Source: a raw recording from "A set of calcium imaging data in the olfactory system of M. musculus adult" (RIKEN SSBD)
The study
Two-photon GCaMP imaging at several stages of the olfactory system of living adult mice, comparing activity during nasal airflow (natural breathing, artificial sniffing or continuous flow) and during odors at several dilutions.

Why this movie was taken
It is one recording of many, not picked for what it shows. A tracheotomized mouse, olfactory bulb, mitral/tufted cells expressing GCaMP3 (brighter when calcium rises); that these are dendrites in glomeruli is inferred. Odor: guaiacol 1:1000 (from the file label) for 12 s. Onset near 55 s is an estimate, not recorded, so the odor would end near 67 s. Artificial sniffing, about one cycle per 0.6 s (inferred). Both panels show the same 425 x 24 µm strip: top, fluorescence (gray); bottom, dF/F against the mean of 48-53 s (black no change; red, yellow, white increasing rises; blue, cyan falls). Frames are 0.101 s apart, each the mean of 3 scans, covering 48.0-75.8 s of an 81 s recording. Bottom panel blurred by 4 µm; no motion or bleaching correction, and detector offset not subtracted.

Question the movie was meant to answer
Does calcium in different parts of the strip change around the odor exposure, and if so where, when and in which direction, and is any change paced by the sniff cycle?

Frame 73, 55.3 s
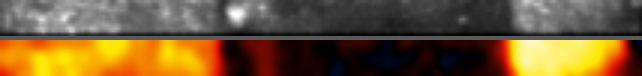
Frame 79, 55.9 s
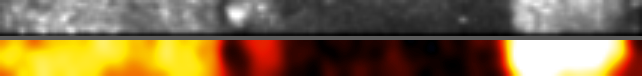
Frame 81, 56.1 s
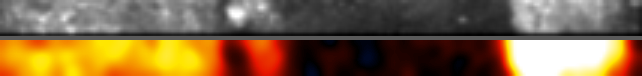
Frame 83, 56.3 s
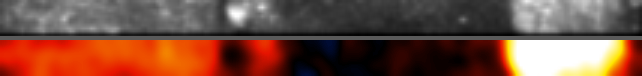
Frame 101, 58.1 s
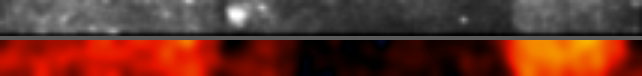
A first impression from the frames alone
During its decline the far glomerulus loses calcium in sniff-paced steps, each at the moment the near side rises. Seen in the traces described in the notes: the steepest falls at about 56.4-56.5, 56.9-57.1 and 57.6-57.8 s coincide with near-side rises, with near-plateaus between. Ordinary adaptation under pulsed input should still give a small rise per sniff, and passive decay should be smooth. The reversed sign implies that each inhalation actively removes drive. Inference: each odor pulse pushes the axons deeper into block, or sniff-excited interneurons suppress transmitter release or the tufts. A remaining possibility is a very late response phase, in which the glomerulus rises between inhalations on top of a steady fall.

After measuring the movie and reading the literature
A strongly driven glomerulus drops at each sniff
In four of four repeat trials, one mouse olfactory glomerulus that first responded strongly to guaiacol then lost its calcium signal in steps, falling fastest as each sniff excited a neighboring region and nearly pausing in between, the reverse of its usual timing; why is not settled.

The strip holds two guaiacol-responsive regions that follow the same sniffs differently. The near side gives a calcium pulse at every sniff. The far glomerulus jumps to a dF/F of 2.2-3.0 within about half a second, then collapses to or below its starting level over about four seconds.

The reader's observation about that collapse holds. In sniffs 3-6, the far glomerulus falls faster around the near-side rise than between rises in 15 of 16 sniffs over four trials, and its steepest fall lies within one frame (0.1 s) of that rise in 16 of 16. Sniff 7 gives 3 of 4 and sniff 8 gives 2 of 4, near the floor. Between falls it mostly plateaus; clear net rises are few. The reversal is temporary. The odor-free airflow rhythm of 6-11% has a peak about one third of a cycle earlier; in late odor the small remaining rhythm is back near that phase, and in recovery the two regions rise together.

Could processing have produced it? Averaging three scans of a smooth or in-phase decay gave the observed correlation in 0 of 150 simulated trials each. Blurring is confined to the bottom panel, apart from light smoothing of the top panel that I measured, and no frames saturate. Tissue between the regions is modulated 0.1-0.9%, against 3.3-4.3%. Against this, bright-spot movement correlates weakly to moderately with the falls, and the gap beside the glomerulus shows 3.65% modulation in one trial, of opposite phase. Neither explains the signal.

The cause is untested. Ordinary in-phase adaptation has the wrong sign, so that part of the reader's argument stands. That each inhalation actively removes drive does not follow: a late positive pulse gives the same correlation, and notch and late-pulse models fit equally well in 4 of 4 trials. Sniff-averaged falls are slower than the glomerulus's own falls in recovery, although the steepest single frames match or slightly exceed them in three trials.

My best guess is adaptation or depolarization block of the sensory axons (about 40%), because the normal rhythm nearly disappears afterwards and returns strongly after odor. Delayed excitation and inhibition inside the bulb remain open. Changing sniff interval, imaging axons and GABA blockers would decide.

The nearest paper opened, PMC8059884, reports strong adaptation of glomerular input at higher concentration. The remaining new part is reversed timing during the decline. The claim covers one glomerulus, one odor dilution and one sniff rate, and the probable source paper could not be read.

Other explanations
1. Late positive response, or progressive delay of a normal pulse, on a smooth fall, without block (about 30%). A pulse delayed 0.3 s gives r about -0.7 in simulation, and the late-pulse model fits as well as the notch. Weak evidence against: binned drive shows a short dip with quick return in sniffs 3 and 4, but this is a pooled deconvolution with an assumed decay time and the fits do not confirm it.
2. Lateral or presynaptic inhibition from sniff-excited interneurons (about 22%). For: falls coincide with the near-side rise, within 1 frame in 16 of 16. I withdraw my earlier point that the fall leads: the near side also begins rising one frame before its steepest rise. Against a simple effect of the near region: in recovery both rise together. Interneurons of the far glomerulus remain possible.
3. Artefact (about 5%). Mid strip 0.1-0.9% and bright cell 0.2-1.3% against 3.3-4.3%. Near pulses persist at about 16% at 62-66 s without reversed far signal. Counter-evidence: bright-spot x shift correlates 0.39-0.62 with the far derivative, though its SD is about 0.2 px; the dark gap beside the far glomerulus is modulated 3.65% in trial 8, in phase with the near side, opposite to the far signal (0.7-0.9% in the other three); the small spot is modulated 0.6-11% and is too noisy to use.
4. Ordinary in-phase adaptation, with tonic drive or saturation: wrong sign (+0.29 to +0.52; +0.58 mean, 0 of 150 runs at or below -0.58).

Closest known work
Nearest opened: PMC8059884 (passages). Glutamate onto mitral/tufted dendrites changes from steady inhalation-driven transients to strong adaptation as concentration rises; adapting, biphasic and tonic patterns occur, and calcium matches glutamate. What is left as new: an adapting glomerulus turning to opposite sniff timing for about four sniffs before going silent. The passages read do not describe that.
PMC8578712 (passages): blocking postsynaptic circuits reduces adaptation across inhalations for some responses, which keeps bulb inhibition open.
PMC7198493 (passages): OMP-lacking receptor neurons fall silent from sustained depolarization under repeated odor or airflow stimuli; wild-type-like cells do not to that degree, so it is only a precedent.
PMC4585128 (passages): habituation to 30 s odor looks peripheral; cites Lecoq 2009 for fast peripheral adaptation at high concentration. PMC6666444 (Lecoq) could not be opened.
PMC7378796 (passages): odor-evoked phase shift in putative mitral cells and inhalation-linked hyperpolarization in putative tufted cells. A close relative; it bears on how new this is.
PMC5890244 (passages): diverse sister-cell responses, first sniff only.
Not opened: PMC3610170, PMC6597857, PMC7335155.

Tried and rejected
Rejected: display saturation; crosstalk and motion as main cause; in-phase adaptation, tonic drive or saturation; 3-scan averaging of a smooth or in-phase decay (r +0.04, SD 0.16, minimum -0.38 for smooth; 0 of 150 runs at or below -0.58 for each).
Tried and undecided: notch against late pulse.
Dropped from my own first draft: that the notch shape favors interruption, that the fall leads the near side, and that no fall is faster than passive decay.

